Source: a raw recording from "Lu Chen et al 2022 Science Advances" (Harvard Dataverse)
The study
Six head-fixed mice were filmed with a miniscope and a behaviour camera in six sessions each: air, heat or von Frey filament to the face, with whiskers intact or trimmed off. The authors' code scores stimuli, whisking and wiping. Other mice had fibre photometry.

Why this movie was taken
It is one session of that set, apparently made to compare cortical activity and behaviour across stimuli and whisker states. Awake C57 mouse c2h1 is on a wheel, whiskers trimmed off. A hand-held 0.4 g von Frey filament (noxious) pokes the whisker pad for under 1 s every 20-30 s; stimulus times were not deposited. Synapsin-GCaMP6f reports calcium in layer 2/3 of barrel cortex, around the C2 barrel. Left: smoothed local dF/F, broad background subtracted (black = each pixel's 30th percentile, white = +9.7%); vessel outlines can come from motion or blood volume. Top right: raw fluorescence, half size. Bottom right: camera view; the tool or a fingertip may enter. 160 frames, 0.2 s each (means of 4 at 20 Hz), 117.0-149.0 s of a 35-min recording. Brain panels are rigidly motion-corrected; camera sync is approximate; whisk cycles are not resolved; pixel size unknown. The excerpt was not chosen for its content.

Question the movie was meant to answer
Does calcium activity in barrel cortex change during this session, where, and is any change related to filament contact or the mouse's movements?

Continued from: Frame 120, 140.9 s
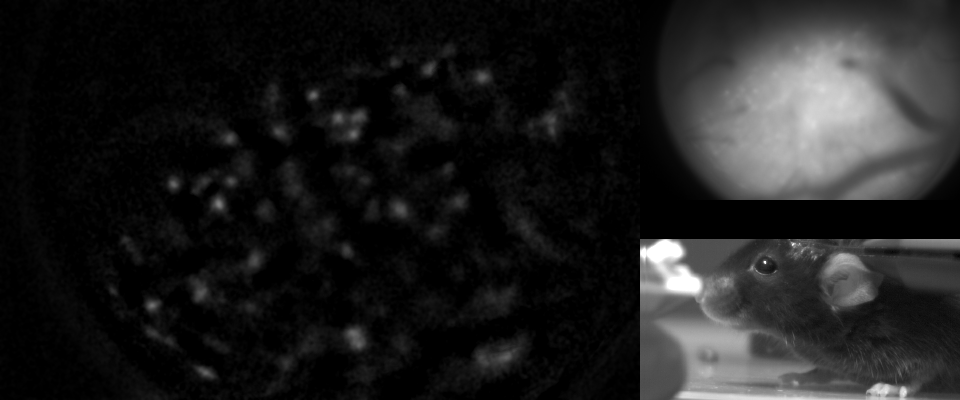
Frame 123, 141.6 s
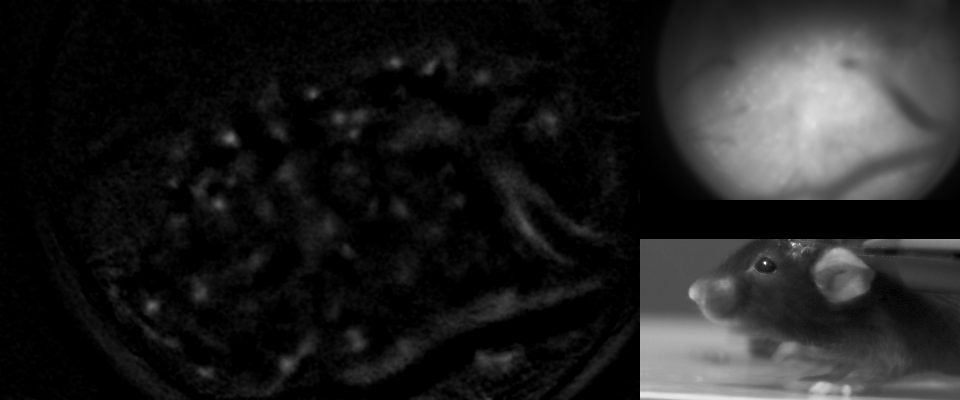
The mouse reacts to the press, and layer 2/3 begins to brighten broadly as it does, while its single cells show no matching surge. The eye narrows sharply and the head and trunk begin to shift by 141.2 s, with the fingertips still at the snout. By 141.4 s a forepaw is lifted toward the chest as the hand draws back, and by 141.6 s the filament is gone, the eye has reopened and the limbs are repositioned. The reaction starts about a second after probable contact, slightly later than at the first poke, and with the eye closing it is probably defensive, although the paw is not seen wiping the face.

Raw fluorescence of the field was flat until 141.2 s and is about 3% up by 141.4-141.6 s, so the shared signal starts with the movement and not with contact. Meanwhile most compact cells, including the upper mid-field group and several in the far-side cluster, dim in the local map. Falling calcium may contribute, but paired bright and dark vessel bands and a shifted field edge appear together, so brain displacement or defocus probably explains much of this shared loss and could affect the early broad rise. One cell on the side away from the vessels brightens by 141.4 s and then eases slightly while neighbours fade; this could be touch- or movement-related firing.

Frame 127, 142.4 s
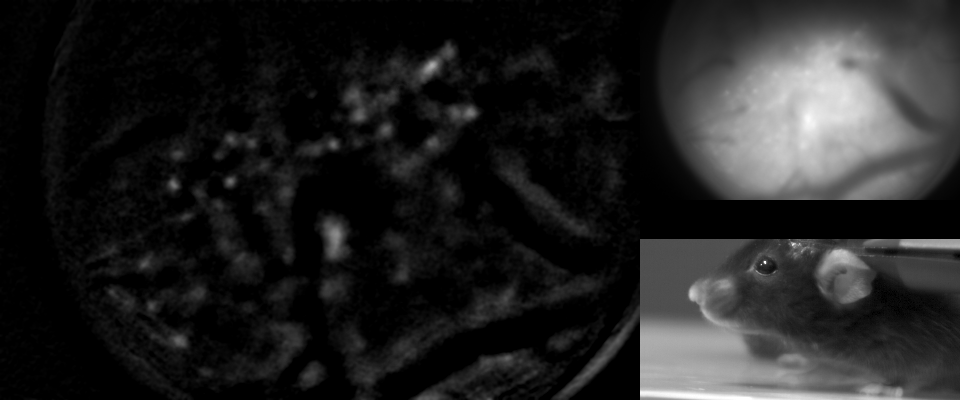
Layer 2/3 brightens as a whole while the mouse moves over the wheel, within a second of the filament's withdrawal, much as after the first poke. Raw fluorescence of the field climbs from about 3% to 10% above its pre-contact level between 141.6 and 142.2 s and is easing by 142.4 s. A forepaw changes position in nearly every frame and the surface marks are carried out of view, so the mouse is stepping, with its head fixed and its eye wide. Movement or arousal fits this shared rise best, although delayed nociceptive input also fits.

Single cells are recruited selectively on top of it. A cell at the upper margin brightens by 141.8 s, peaks near 142.0 s and holds. The upper mid-field group flares by 142.0 s and then eases, as a cell near the head of the large vessel emerges by 142.2 s and strengthens. These staggered, opposite changes favour cell-specific firing.

A large soft patch also grows in the mid-field from 141.8 to 142.4 s. It lies across the vessel-like strip from the large spot that followed the first poke, so it is not the same source returning. It sits on the brightest raw fluorescence, and the strip beside it also brightens in the raw image, only less, so the strip's darkening here comes partly from background subtraction. Neuropil calcium, displacement or a blood-volume change could produce the patch.

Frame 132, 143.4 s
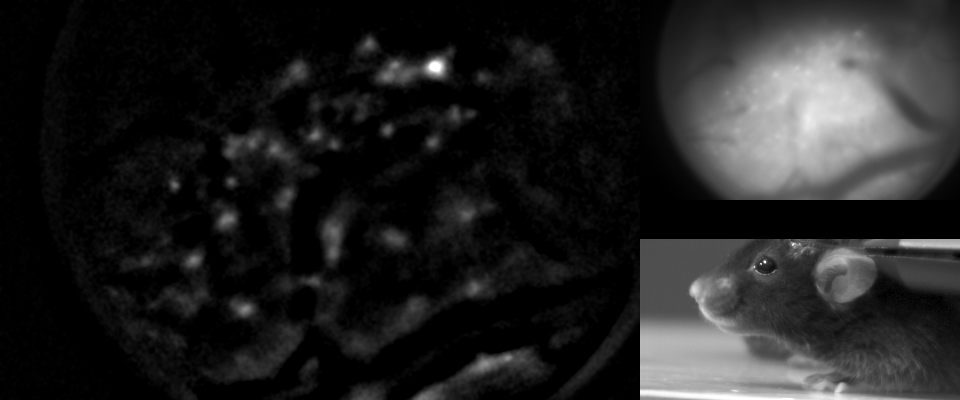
Layer 2/3 neurons fire in a second, staggered round of recruitment as the mouse keeps stepping, about two seconds after the filament left. The upper-margin cell that had held steady since 142.0 s climbs steeply from 143.0 s and is the field's strongest signal by 143.4 s, probably through a fresh burst of spikes. A matching point in the raw fluorescence supports a real soma. On the side away from the large vessels, one cell brightens from 142.8 to 143.2 s, and others lower down follow by 143.4 s, while the upper mid-field group fades.

The forepaw shifts until about 143.2 s and then nearly settles, so these rises span the stepping and its end. Movement or arousal fits, but delayed nociceptive or spontaneous drive is not excluded.

The large mid-field patch dims and narrows after 142.8 s while its dark neighbouring strip persists, so they no longer change in step. Vessel bands still vary, leaving its origin, and that of a soft spot emerging beside it, uncertain.

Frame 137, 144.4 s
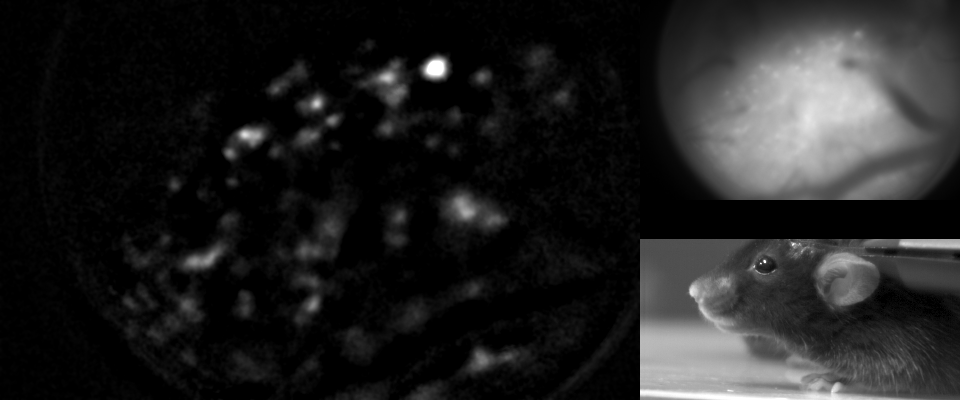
Layer 2/3 neurons keep firing strongly as the mouse settles, nearly three seconds after the filament left, so continued stepping is not needed to sustain this round. The upper-margin cell reaches the top of the display range by 143.8 s and stays there, which suggests repeated spiking, although clipping hides any further rise or early decay. On the side away from the large vessels, a diffuse patch gives way to a compact pair that peaks near 143.8 s and then eases, while a cell between it and the upper margin climbs steadily to 144.4 s. A group toward the large vessel also strengthens and is still rising slowly at 144.4 s. These different time courses favour separate bursts, even as the field-wide fluorescence subsides.

The forepaw, eye and trunk barely change, though the ear flicks at about 144.0 s, so small movements continue. Lingering arousal, delayed nociceptive input and spontaneous firing remain candidates. The large mid-field patch blurs and fades as its dark strip and the lower vessel band weaken, which fits an optical or vascular contribution to it; refocusing may also sharpen nearby cells.

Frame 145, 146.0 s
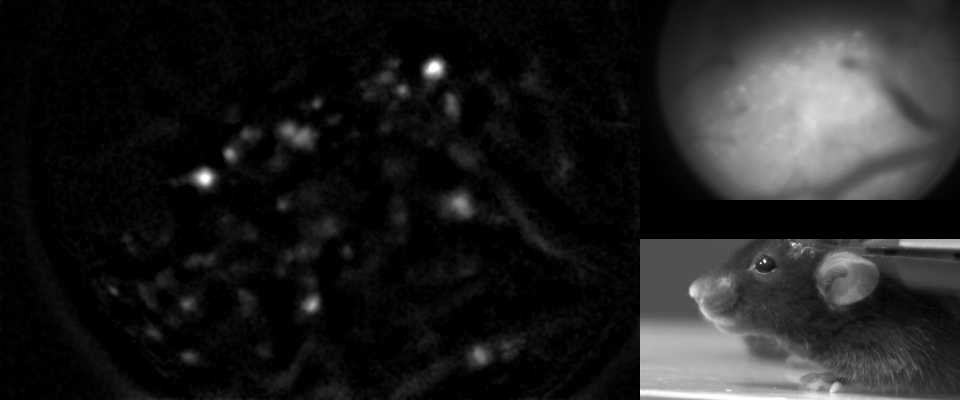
Layer 2/3 is quieting overall, yet one neuron fires a strong burst while the mouse is still and untouched, about three to four seconds after the filament left. On the side away from the large vessels, this cell is only a soft patch at 144.6 s but reaches the top of the display range by 145.0 s. It stays there through 145.4 s, then eases by 146.0 s, as expected when a burst of spikes slows and calcium is cleared. A nearby group strengthens by 145.0-145.4 s while the adjacent pair fades, which favours cell-specific firing. The upper-margin cell begins to shrink after about two seconds near the ceiling, so its repeated spiking is probably waning.

Many other cells dim, including the group toward the large vessel after 145.2 s, much as activity ebbed about four seconds after the first poke. Waning arousal could explain both, but streaks along the large vessel and a shifted field edge appear by 145.0 s, so displacement or refocusing may exaggerate this decline.

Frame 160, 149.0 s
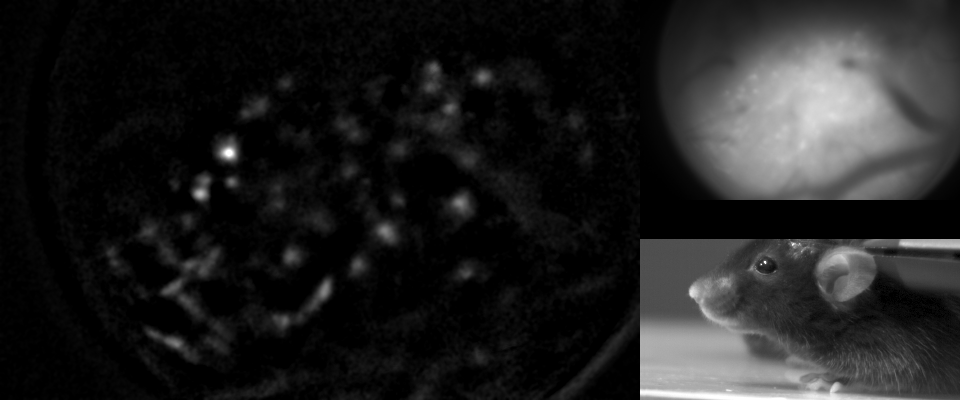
Layer 2/3 passes its strongest firing from neuron to neuron while the mouse is untouched, about five to seven seconds after the filament left. The far-side cell that had burst dims to about half by 147.0 s, as its immediate neighbour climbs to near the display ceiling by 146.4 s. That neighbour eases by 147.2 s, then surges back to near the ceiling by 147.4-147.6 s and remains strong to 149.0 s, so it probably fires at least two bursts. The upper-margin cell fades progressively to a faint spot, and a cell beside it appears by 148.0 s and persists. These different time courses between close neighbours favour separate bursts.

The mouse is not fully still: its ear and trunk shift between about 147.2 and 147.8 s, and raw fluorescence across the field rises about 5% by 147.8 s, together with the neighbour's second burst. A small movement or arousal change may therefore have helped to drive it.

From 148.0 s, elongated and then branching streaks appear low on the far side as the field edge shifts. They look more like vessel borders than somata, so displacement or refocusing probably explains them.

Across this excerpt, scattered activity changes constantly, and the strongest field-wide rises follow the two reactions and the running or stepping after them. Smaller shared rises occurred without touch, some just after small face or ear movements, so two trials cannot separate movement, arousal and delayed nociceptive input.

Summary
Layer 2/3 of barrel cortex shows two layers of activity here: scattered neurons whose active set changes within seconds, and a shared, field-wide rise visible in raw fluorescence but subtracted from the local map. Neurons were turning over before contact (117.0-119.4 s). The filament met the snout at about 119.8 s and slid over the whisker pad; the eye narrowed by 120.4 s, the body moved from 120.6 s, and the mouse ran from about 122.2 to 124.2 s. Field-wide fluorescence rose only 1-2% during contact, then climbed to about 15% near 122.6 s (display scale), while many cells brightened. Activity thinned to its quietest state near 132.5 s. Without touch, it rebounded at 134.7-135.1 s, just after a snout movement, and again near 137 s. A second press (about 140.1-141.4 s) left the field flat until the eye narrowed and the body moved at 141.2 s; fluorescence then rose about 10% by 142.2 s as the mouse stepped. A few cells fired strongly from 143 to 149 s. Brain displacement or refocusing probably distorted some changes, including the local dimming at 141.6 s.

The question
Partly answered. Calcium activity clearly changes: in scattered cells across the field, and as a broad rise larger away from the large vessels after the first poke. The local map has broad signals removed, so it cannot rule out a barrel-shaped response. Both large rises began with the mouse's reaction and grew during running or stepping, and about a second of the second contact alone produced no field-wide change. Movement or arousal is therefore the best-supported driver, as expected from the increase in layer 2/3 activity at running onset in barrel cortex (PMC6565743). Some single cells brightened around contact (119.8-120.4, 140.5-140.9 s), but similar turnover preceded touch. Delayed nociceptive input remains possible because each movement followed a poke. In the same mouse with whiskers intact, one broad rise began with movement, but another began about 0.8 s before the body moved as the filament arrived. Two pokes, approximate sync and unresolved whisking prevent firm attribution.

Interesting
1. The field-wide rise follows the reaction and not contact: flat from 140.1 to 141.2 s, then about 10% by 142.2 s. I am fairly sure of the order, less of the cause. Calcium in neuropil and out-of-focus cells is likely, with blood and displacement possible. Pokes too weak to cause movement, unprompted runs and a calcium-independent reference channel would test it.

2. Smaller untouched rises accompany small movements: the snout at 133.9-134.5 s before the rebound, the ear and trunk at 147.2-147.8 s. I am moderately sure of the pairing, unsure of its direction. Pupil and stump-whisker tracking over the full session would test whether spontaneous waves occur without any face movement.

3. Close neighbours exchange strong firing: one far-side cell dims as the next climbs (146.0-147.0 s), although both then rise again near 147.4-147.6 s. Local inhibition could contribute, but chance turnover is as plausible. I am fairly sure of the exchange, unsure of its cause. Pairwise correlations against shuffled data, then interneuron silencing, would test it.

